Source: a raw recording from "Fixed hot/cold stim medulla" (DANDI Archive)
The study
The authors image larval zebrafish by two-photon microscopy while the water flowing past is warmed and cooled, to ask how medulla neurons represent hot and cold.

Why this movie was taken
It is one of many optical planes recorded one after another, each during its own run of the same sequence; it was not chosen for what it shows. Fish 94 (5 days old, nac -/-; Elavl3-H2B:GCaMP6s), plane index 5, aimed at the medulla; neighbouring regions may be included. The calcium indicator is in neuronal nuclei: each small spot is a nucleus, brighter when its neuron is active. One grey panel, 171 frames, 0-1068 s, each a 6.3 s average of 15 raw frames, so faster changes are blurred. Pixels 0.893 µm (field about 400 µm). Approximate temperatures: near 24.7 °C until 32 s; 19.3 at 81 s; 24.4 at 105 s; 30.1 at 169 s; 28.5 at 197 s; 32.9 at 226 s; near 31.9 until 310 s; 19.4 at 417 s; 18.4 at 501 s; near 24.8 at 546-632 s; near 31.5 at 666-737 s; 25.4 at 815 s; near 18.4 at 929-973 s; 27.9 at 1013 s; 25.3 at 1053 s; 28.1 at 1068 s. Light smoothing, fixed contrast, no motion or bleaching correction; focus may drift, and orientation may be rotated or mirrored.

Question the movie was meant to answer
Does nuclear calcium signal in this plane vary with water temperature, and if so where and when?

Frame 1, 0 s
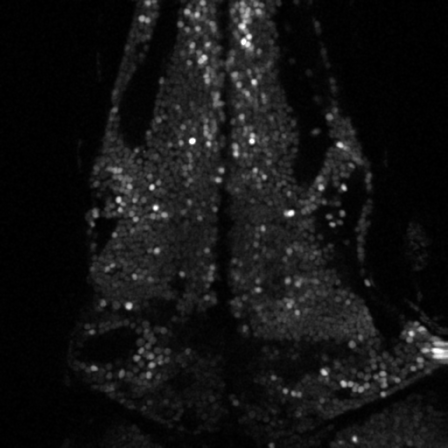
The hindbrain of a 5-day-old zebrafish is seen here with the water at its 24.7 °C baseline, before any heating or cooling. Two halves packed with neuronal nuclei flank a dark midline and narrow toward one end, probably the caudal medulla. The dark band near the broad end is probably mostly neuropil, where axons and dendrites lack the nuclear indicator. The lateral pockets are darker still, almost free of signal, and may be neuropil or spaces without neurons. The larger, looser nuclei beyond the band may be cerebellum or another neighbouring region.

In other larval zebrafish work, thermosensory neurons of the trigeminal ganglion carry temperature signals from the skin into the hindbrain, where neurons transform them into responses to temperature level or change and pass them to swim circuits. When a neuron fires, calcium enters, reaches the nucleus and brightens H2B:GCaMP6s, with a lag and slow decay. The experiment asks which medullary neurons follow heating, cooling, or both.

Most nuclei are dim, while scattered ones are bright, including a few in each half beside the midline and clusters along the lateral margins. These neurons may be tonically active or recently active, but they may simply express more indicator; one frame cannot separate these, and none can yet be called temperature-responsive.

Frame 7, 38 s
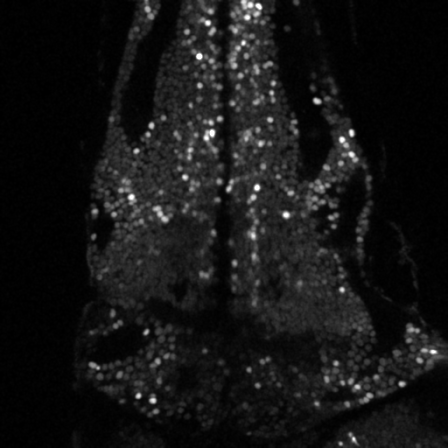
The hindbrain shows its first coordinated activity of this run just as cooling begins. Between 31 and 38 s, neurons in a longitudinal column beside the midline, in one half of the broader, probably rostral, hindbrain, brighten together, as do scattered neurons in the same half toward the narrow caudal end. The mirror-image column stays much dimmer. Nearby nuclei hold position, so calcium entry is a better explanation than focus drift for this step.

Elsewhere in larval zebrafish, hindbrain neurons lie in longitudinal stripes that share transmitter type, and one-sided activity often accompanies turns. This burst could therefore be an early cooling response, a swim command or spontaneous activity; one frame at the onset cannot decide.

Most earlier changes, between 0 and about 19 s, are probably not neural: whole sets of nuclei are replaced and fine processes come into view, as when focus drifts. The steadier frames at 25–31 s are a better baseline than 0 s.

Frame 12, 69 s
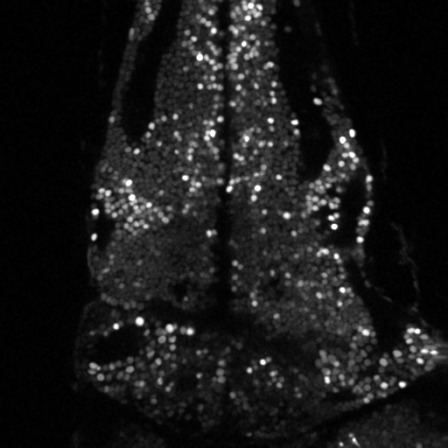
As the water cools toward about 20 °C, the hindbrain is recruited broadly, and mean signal over the whole field is already about a quarter above baseline. Lateral neurons in both halves are among the strongest, making them this run's first good candidates for a cold response. In the half opposite the earlier column, a lateral cluster brightens stepwise from about 50 s, with many nuclei staying in place as they rise. The other half's lateral cluster and the thin chain of cells outside it brighten too, and so do many medial and caudal medullary neurons on both sides. This bilateral, sustained ramp fits neurons driven by cold or by falling temperature, perhaps with trigeminal input, though arousal or swimming could also recruit them.

The column beside the midline instead fades over about 30 s while cooling continues. That fits a brief burst followed by slow decay of nuclear calcium, and weakens the idea of a sustained cold signal.

Large nuclei at the broad end roughly double in brightness from 57 s. Some nuclei there and in the adjoining lateral hindbrain appear or vanish, so slight focus drift may contribute, but the tissue pattern is steadier than before.

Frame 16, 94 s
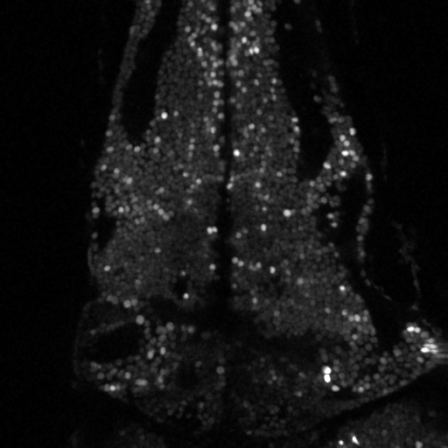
The lateral hindbrain neurons lose activity as soon as cooling ends, which strengthens their candidacy as cold-responsive cells. Their clusters in both halves, and the thin chain outside one of them, stay bright through 82 s, near the coldest point (about 19.3 °C). They then dim at 88 s and more strongly by 94 s, as the water rewarms through about 22 °C. Because the coldest moment is also the moment cooling stops, this fall fits neurons following either cold level or falling temperature, with nuclear calcium clearing over several seconds.

The fall is not confined to these clusters: large broad-end neurons and many medial and caudal nuclei dim too, so a shared arousal or swim state could also be ending. By 94 s some nuclei have been replaced, so focus drift, perhaps itself linked to temperature, probably contributes. It does not explain everything, because several medial nuclei stay bright in place.

Two neighbouring neurons at the broad end do the opposite. They brighten at about 75 s, as the water nears 20 °C, and are still very bright at 94 s while their neighbours dim in place. One neuron beside the midline is also bright at 88–94 s. These could report cold level with slow decay, rewarming, or spontaneous firing; longer cold would separate these.

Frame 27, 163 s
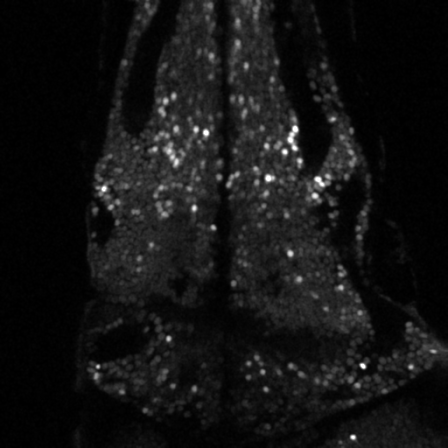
Heating recruits a different set of medullary neurons from cooling, but only after the water is well above baseline. Cells along the inner margins of both lateral pockets stay dim through 150 s, then brighten abruptly by 163 s, about 20 s after warming began, as the water passes about 28–29 °C; on the chain side their signal nearly doubles. This bilateral rise makes them the run's first candidates for a warm response, perhaps with a threshold above 27 °C. Tissue texture and some nuclei also change between 151 and 163 s, so movement or focus shift may have added to the step.

Small lateral groups beside the pockets, and neurons nearer the midline in both halves, are already bright at 113–138 s. The water is then steady near 24.5 °C, so they cannot be answering ongoing warming. An after-effect of the earlier rewarming, a swim-related burst or focus drift is possible. Many of the medial cells dim by 151 s. A column beside the midline opposite the chain lights at 151–157 s and is gone by 163 s, more like a brief burst than a temperature signal.

The broad-end pair and midline neuron I noted at 94 s lose their signal by 107–119 s, near baseline temperature. This argues against a sustained warm response and fits cold drive that ended.

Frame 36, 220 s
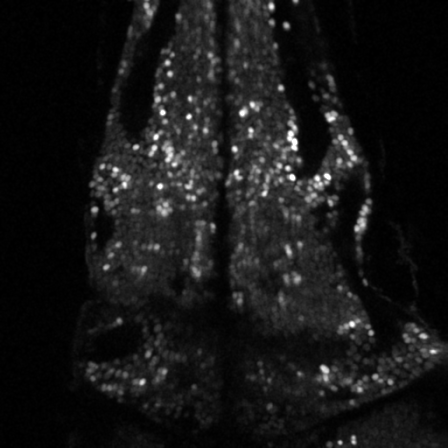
Near its hottest water so far, the hindbrain shifts from local activity to widespread recruitment. Just after the first warm peak, by 176 s, neurons form a bright column beside the midline in the thin chain's half, where a column fired at 38 s; it fades by about 207 s and returns at 214 s. By 220 s the opposite column is bright as well. Columns active in both cooling and heating, and not tied to one side, fit turning or swim circuits better than a temperature code. In other larval zebrafish work, rostral hindbrain populations alternate between sides and bias turn direction [PMC4841782].

By 220 s many medullary neurons in both halves are bright at about 32 °C, probably reflecting strong heat drive, arousal or escape effort. Nuclei smear along the body axis at 214 s and the tissue pattern jumps by 220 s, so the fish probably moved, and some newly bright cells may have shifted into focus.

Neurons along the inner margins of both pockets stay bright through the 28.5 °C dip, consistent with sustained warm activity. The thin chain brightens too, so my cold-specific reading of it now looks wrong.

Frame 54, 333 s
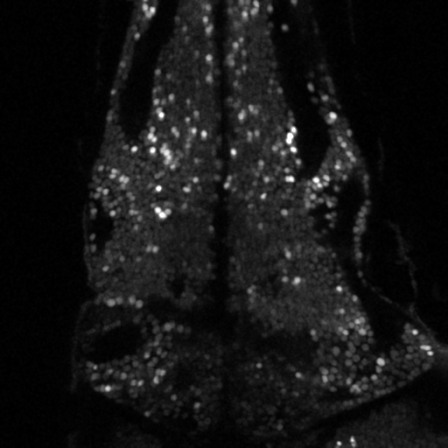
The medulla settles into a sustained response to heat, with repeated bursts of probable motor activity on top. Neurons along the inner margin of the lateral pocket in the thin chain's half, and a compact cluster in the opposite half, stay bright throughout the plateau near 32 °C. Persistent firing that follows heat level would explain this, although high indicator expression could contribute. They are still bright at 333 s, after about 20 s of cooling, so slow calcium decay or a threshold below about 29 °C is possible.

Many medial neurons instead rise and fall during steady heat: the column noted at 220 s fades by 239 s, medial cells in both halves brighten around 276 s, and a column in the thin chain's half brightens at 314 s, then fades. Nuclei smear along the body axis at 258 and 314 s, supporting a link to swimming or struggling.

The thin chain dims before and during early cooling, perhaps through adaptation or reduced arousal. New nuclei near the broad end from 295 s probably reflect focus drift.

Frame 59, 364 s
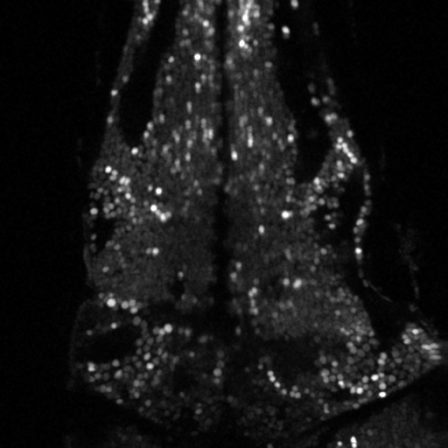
The warm-active neurons switch off as the water cools from about 29 to 26 °C. Those along the pocket's inner margin in the thin chain's half weaken steadily from about 340 s, have lost roughly half their added signal by 352 s near 27 °C, and are close to baseline by 364 s, while nearby medial nuclei remain bright. This strengthens the case for heat-level firing, with slow calcium clearance adding to the lag, although movement may exaggerate the loss. In the opposite half, medullary cells beside the pocket also dim, but a compact group farther rostral stays bright, so it does not simply follow heat.

Lateral clusters and the band next to the thin chain brighten, and so does a row of neurons at the caudal edge of the broad-end region opposite the chain. The water is still above the starting baseline, so this returning cooling response suggests sensitivity to falling temperature rather than to cold. A row of cells along the opposite pocket lights at 352 s and fades within two frames, more like a brief burst.

Nuclei smear along the body axis at 346 and 358–364 s, probably from swimming or struggling. An arc of broad-end neurons brightens progressively, from cooling, motor drive or focus drift.

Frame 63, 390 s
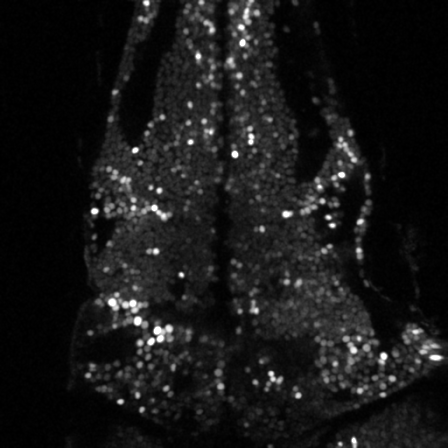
Cooling from about 26 to 22.5 °C recruits neurons at the broad, probably rostral, end of the hindbrain. In the half opposite the thin chain, a band of large nuclei brightens from 371 s, is very bright by 377 s and stays so through 390 s. Many hold position as they rise, and fewer cells in the other half brighten too. Broad-end neurons also rose during the first cooling, so the repeat supports a cooling response. When the band lights up the water is about 24–25 °C, close to the baseline at which the same region was dim, so the falling temperature, rather than cold itself, is the likelier drive. Temperature-linked focus drift could add to the rise.

The swim-like disturbance ends: smeared medial nuclei become round by 377–383 s and many medial cells dim, so the broad-end rise outlasts it. Some cells beside the thin chain's pocket brighten, but part of the opposite lateral cluster dims, so lateral neurons do not follow cooling uniformly.

The arc I noted at 364 s gives way to a differently arranged group by 383–390 s, so focus drift now explains it better than cooling.

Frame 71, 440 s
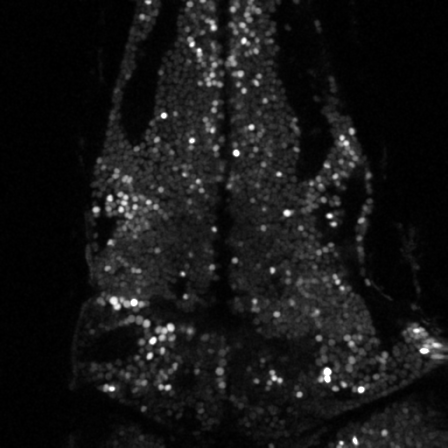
Hindbrain recruitment by cooling peaks at about 408–421 s, then weakens although the water stays cold. In the thin chain's half, densely packed small neurons just caudal to the broad-end large cells brighten together by 402–415 s, as water nears 19.4 °C, and mostly fade by 433–440 s. The opposite lateral cluster also intensifies by 415–421 s, then partly dims. The large-cell band opposite the thin chain holds its peak through 421 s and then weakens as well. All of these turn down within about 10 s of the end of fast cooling at 417 s, which fits neurons driven by falling temperature, or adapting quickly to cold; a brief motor or arousal state remains possible.

A few neurons behave differently. The compact broad-end pair in the chain's half, which lit near 20 °C during the first cooling, brightens again from about 402 s at nearly the same temperature and does not fade. These two are now the best candidates for reporting cold level. A neuron beside the midline in the chain's half, already bright during the early cooling, also stays bright.

The tissue pattern changes little between frames here, so focus drift is a smaller worry than before. My 94 s suggestion that lateral neurons may follow cold level now looks too simple.

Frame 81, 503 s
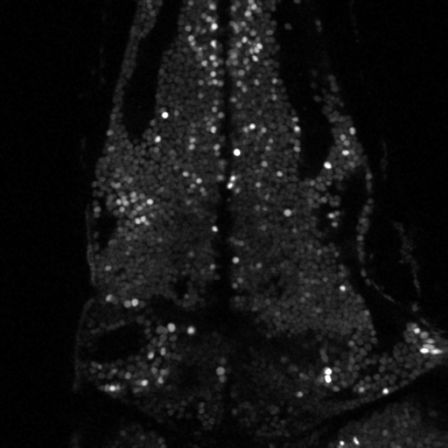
Sustained cold does not hold the hindbrain at its peak response: activity keeps declining although the water stays near 18–19 °C. In the half opposite the thin chain, the large broad-end neurons lose half of their added signal within about 25 s of the end of fast cooling and are near baseline by 471 s, while the row at the caudal edge takes about 40 s to halve and is still fading at 503 s. The thin chain and neighbouring lateral cells also weaken. With no smearing to suggest strong movement, this fits drive from falling temperature, or adaptation to cold, with slow nuclear calcium decay stretching the decline.

A minority behaves differently. The compact broad-end pair in the chain's half stays at full brightness throughout, as expected of tonic cold neurons, and a neuron beside the midline does the same. Part of the opposite lateral cluster stays active, a pair beside the midline brightens by 471 s and persists, and a cell along the chain-side pocket does likewise. Rewarming will test whether cold sustains them. One broad-end neuron also brightens, but it sharpens from a blurred spot, so slow focus drift probably contributes to its rise and to some losses nearby.

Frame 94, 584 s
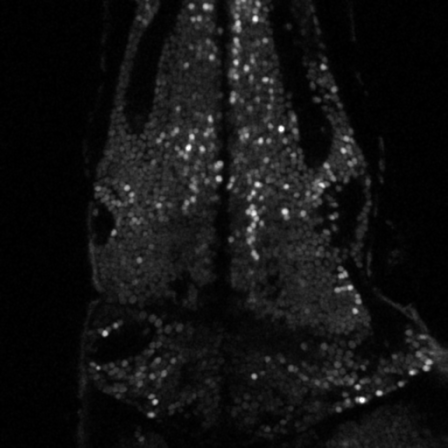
Rewarming silences much of the remaining cold-period activity, and a probable motor burst follows at steady baseline temperature. As the water leaves 18.4 °C, the broad-end pair in the chain's half dims by 515 s and is dark by 528 s, near 22 °C, while the nuclei around it keep their places. Its switch-off on rewarming, after holding steady through the cold, is the clearest sign yet of firing that follows cold level. The lateral cluster opposite the thin chain also dims by 515 s and is nearly gone by 528 s. At 528–534 s two small spots light up near the caudal edge of that broad-end region on the chain side and fade by 540 s; cells close by were bright at 100 s, also early in rewarming, so these may answer warming itself.

The midline pair and the chain-side pocket cell are still bright at 540 s, near 24 °C, and the midline pair remains so at 559 s, so my suggestion that they are tonic cold neurons weakens. The tissue outlines and many nuclei change by 540 s, so focus drift confounds later losses and gains.

By 584 s, a column beside the midline in the chain's half is bright, with medial and caudal neurons in both halves. Axial smearing at 572–578 s suggests movement just before. Because the water is steady near 24.8 °C, this burst strengthens the swim or turning interpretation of earlier columns, although a delayed after-effect of warming remains possible.

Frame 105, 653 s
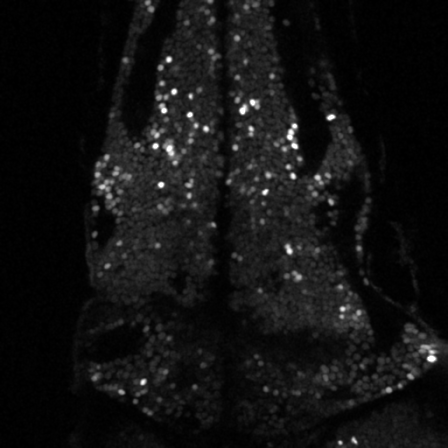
Renewed warming brings back the medullary warm pattern, after repeated bursts of probable motor activity at steady temperature. In the thin chain's half, the column beside the midline fades by 597 s and fires again at 616–628 s while the water stays near 24.8 °C. This recurrence weakens my idea of a delayed after-effect of rewarming and supports a turning or swim circuit; axial smearing at 609 and 641 s fits movement around these bursts.

Neurons along the inner margins of both lateral pockets start to rise at 641–647 s and are strongly bright by 653 s, as the water passes roughly 27 to 29 °C, while the column is gone. That is about the temperature at which they first lit during the first heating, so heat drive is likelier than chance activity. The opposite lateral cluster as a whole hardly changes; a few bright cells there do not yet show a heat response.

Tissue outlines and many nuclei change sharply between 641 and 653 s, so heat-linked focus drift could mimic part of this recruitment; persistence through the plateau will be informative.

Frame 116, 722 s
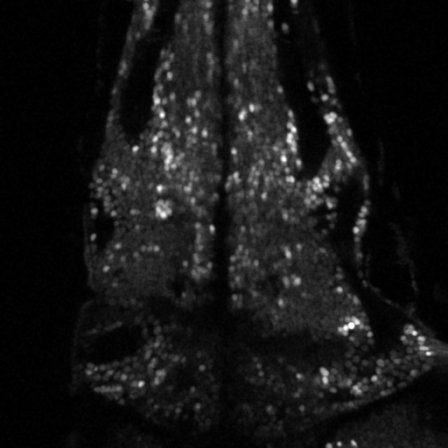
Sustained heat near 31.5 °C holds part of the medulla active, while probable motor columns come and go. Neurons along the chain-side pocket's inner margin stay bright from 653 to 722 s, through both smeared and sharper frames, so brief focus shifts alone cannot explain their signal. A compact cluster in the opposite half, dim at 653 s, brightens by 666 s and keeps building to 722 s, probably the same cluster that was active during the first hot plateau. Both repeats strengthen the case for firing that follows heat level, though the slow build could also come from drift.

The opposite lateral cluster stays nearly flat throughout, so it gives no clear answer to this heating.

A column beside the midline in the chain's half lights at 697–710 s; by 722 s the opposite column is the brighter of the two. A change of side under steady heat favours alternating turn or swim circuits, which in other larvae switch sides more often in warmer water [PMC10171858]. Axial smearing at 666, 691 and 722 s suggests movement. The thin chain and adjoining lateral cells also brighten late, perhaps with arousal.

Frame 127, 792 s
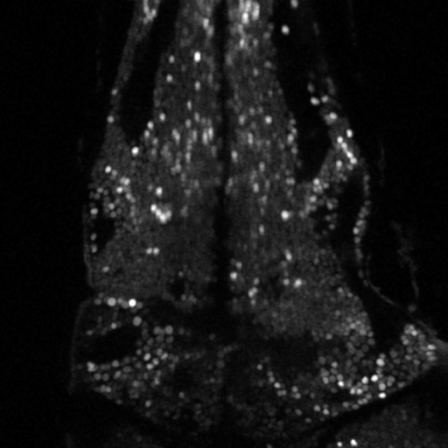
Cooling from about 31.5 to 27 °C reverses the medullary pattern a second time. Neurons along the chain-side pocket's inner margin stay bright through 754 s, weaken over 766–779 s and are mostly dim by 792 s. They also faded during the earlier cooling from heat, at about the same temperature, so the repeat supports firing that follows heat level, with slow nuclear calcium clearance adding lag. The compact cluster in the opposite half stays bright, which weakens my 722 s case for it as a heat-level signal; slow decay or high indicator expression could explain this.

Opposite the chain, the row at the broad-end region's caudal edge brightens from about 741–748 s, within 10 s of the start of cooling and while the water is still above 30 °C, and keeps rising in place to 792 s. It faded during sustained cold, so this early return at warm temperatures favours drive from falling temperature over cold level.

The opposite midline column fades by about 748 s, and the chain-side column is bright at 760 s, another change of side that fits transient motor bursts. Caudal neurons in the chain's half brighten by 792 s, but axial smearing suggests movement, and new broad-end nuclei may reflect focus drift.

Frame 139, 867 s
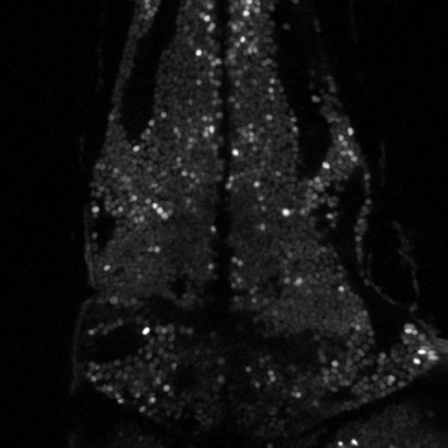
Cooling nearly stops here, and the cooling-recruited neurons fall silent with it. The water drops from about 27 to 25.4 °C by 815 s, then only drifts to about 24.3 °C, roughly a quarter of the earlier rate. Opposite the chain, the row at the broad-end region's caudal edge peaks at 804–810 s, weakens from 817 s and is nearly back to baseline by 867 s. Large neurons just rostral to it flare at 817 s and fade over the next 40 s, and the large neurons of the chain's half also decline. The opposite lateral cluster dims as well. The water is still getting slightly cooler while they fade, so they do not follow cold level; drive from falling temperature, with slow nuclear calcium decay, explains them better. Adaptation could contribute, and slow focus drift may affect single cells.

Axial smearing eases after about 842 s and many medial nuclei become round and dim, consistent with the end of swimming or struggling, so a falling motor state may share in the general quieting. Caudal neurons in both halves stay active.

A few cells differ. One large neuron near the row is bright by 842 s and persists, and a neuron beside the midline in the chain's half is bright from about 820 s. The compact cluster opposite dims only slowly, further weakening a heat-level role.

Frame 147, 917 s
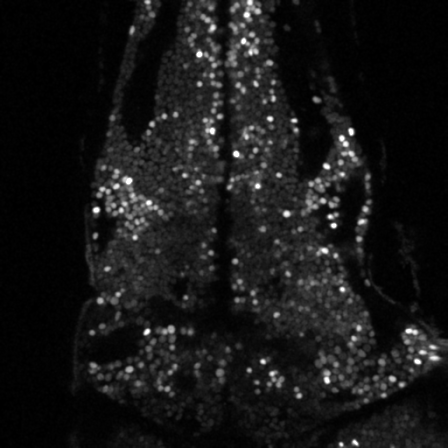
Cooling resumes and recruits the hindbrain again. As the water falls from about 24.2 °C at 873 s to about 20 °C, the lateral cluster opposite the thin chain brightens from about 886 s and keeps building to 917 s; the chain and the cells beside its pocket follow, as do the large broad-end neurons in both halves. Nuclei stay round and mostly in place, so rising calcium explains this better than movement or focus drift. The rise starts within about 15 s of the return of fast cooling, after a fade during the near-steady pause, which fits drive from falling temperature; reaching colder water may add to it.

On the chain side, small neurons just caudal to the broad end brighten by 911–917 s, as they did near 19.4 °C in the second cooling, which makes chance activity less likely. They had stayed dim when the water cooled at a similar rate through warmer temperatures, so these cells may need both cold and cooling. The opposite row at the broad end's caudal edge also partly recovers, and the broad-end pair that stayed bright through the previous cold is returning near 20–21 °C.

Medial and caudal neurons brighten on both sides too, without the smearing of earlier probable movements. Shared cold drive or arousal could recruit them. A few cells along the opposite pocket's margin also rise, so that margin is not purely warm-responsive.

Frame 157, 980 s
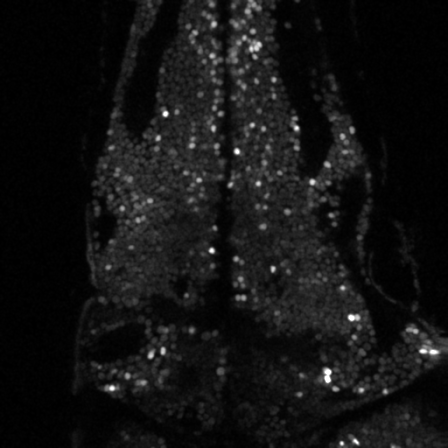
Lateral hindbrain activity peaks as cooling ends, then falls although the water stays near 18.4 °C. On the chain side, small neurons just caudal to the broad end are brightest at 930–936 s and mostly dim by 961 s. The opposite lateral cluster, the thin chain and the large broad-end neurons turn down from about 936–949 s, soon after fast cooling ends at 929 s. Many nuclei hold position without smearing, so falling calcium explains this better than movement. The second cold plateau showed a similar decline, which again favours drive from falling temperature, or adaptation. Slow nuclear calcium clearance probably stretches the decay.

A few neurons outlast the surge. The broad-end pair in the chain's half is at full brightness by 930 s and holds it to 980 s, as it did through the previous cold plateau, and it is the strongest candidate for sustained cold signalling. A neuron beside the midline in the chain's half, already bright before the plateau, also stays bright.

Early rewarming, by 980 s, brings further dimming, while two neighbouring cells farther caudal in the chain's half light up at the edge of the small-cell region. Cells at nearly the same place lit briefly in the first seconds of the earlier rewarmings, so an answer to warming onset is likelier than spontaneous firing. Some broad-end nuclei change, so focus drift confounds single-cell losses there.

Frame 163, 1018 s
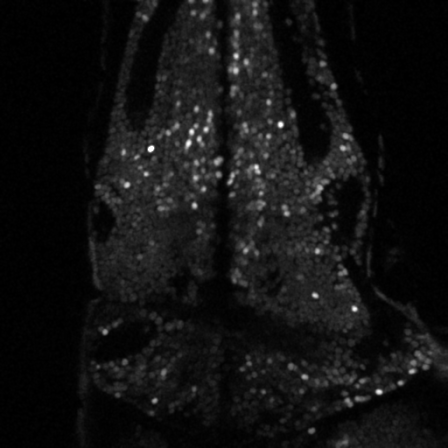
Rapid rewarming from about 18 to 28 °C first quiets the cold-active hindbrain, then recruits a different medial population. Opposite the thin chain, the lateral cluster dims by 986–993 s while many neighbouring nuclei stay in place. The broad-end pair that held through the cold dims by 993 s and is dark by 1005 s, its third switch-off on rewarming, so loss of cold drive fits better than chance, with nuclear calcium clearing over several seconds. The edge cells that lit at 980 s are brightest over 986–993 s and then fade, as expected of a brief response to warming onset. The neuron beside the midline on the chain side stays bright to 993 s, which weakens my suggestion that it reports sustained cold, although slow decay could prolong its signal.

At 1005 s, a medial column in the chain's half and small groups in both halves light up. By 1011–1018 s oblique rows of medial cells opposite are bright, and the column has weakened, so it is probably motor-related. The chain-side pocket's inner margin is still dim at 1018 s apart from a cell or two, although the water has reached 28 °C. A lag, a higher threshold or a missing set of cells could explain this: tissue outlines and many nuclei change from 999 s, so focus drift or movement has moved the plane.

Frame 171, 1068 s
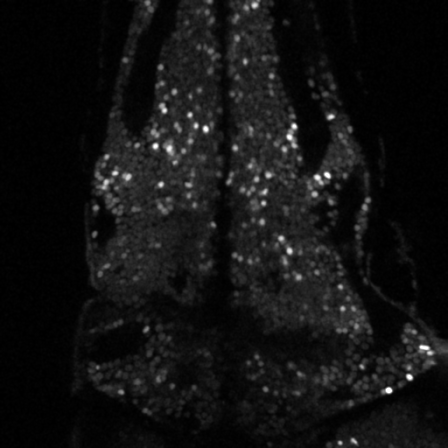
The medulla's apparent activity now switches largely with tissue position, while some lateral neurons stay active as the water dips from about 28 to 25 °C and rewarms. Cells along the chain-side pocket's inner margin, dim through 1030 s, and groups in the opposite medial medulla are clear at 1037–1043 s, when nuclei are round and the water is already cooling through about 26 °C. They weaken or are replaced in the axially smeared frames at 1049–1062 s, then return in much the same arrangement at 1068 s. Synchronous firing could do this, but movement or focus shift is likelier, so this last warming is a poor test of heat coding.

The chain-side midline column follows the reverse pattern: strong at 1024–1030 and 1055–1062 s, absent at 1037–1043 and 1068 s. Its loss between 1062 and 1068 s coincides with a jump in the tissue pattern, so I read earlier columns too confidently as motor bursts; some probably reflect plane changes during movement.

The opposite lateral cluster brightens by 1037 s and remains visible through both tissue states, favouring real activity, perhaps from cooling or arousal. Its earlier activity in heat as well as cold argues against a cold-only role.

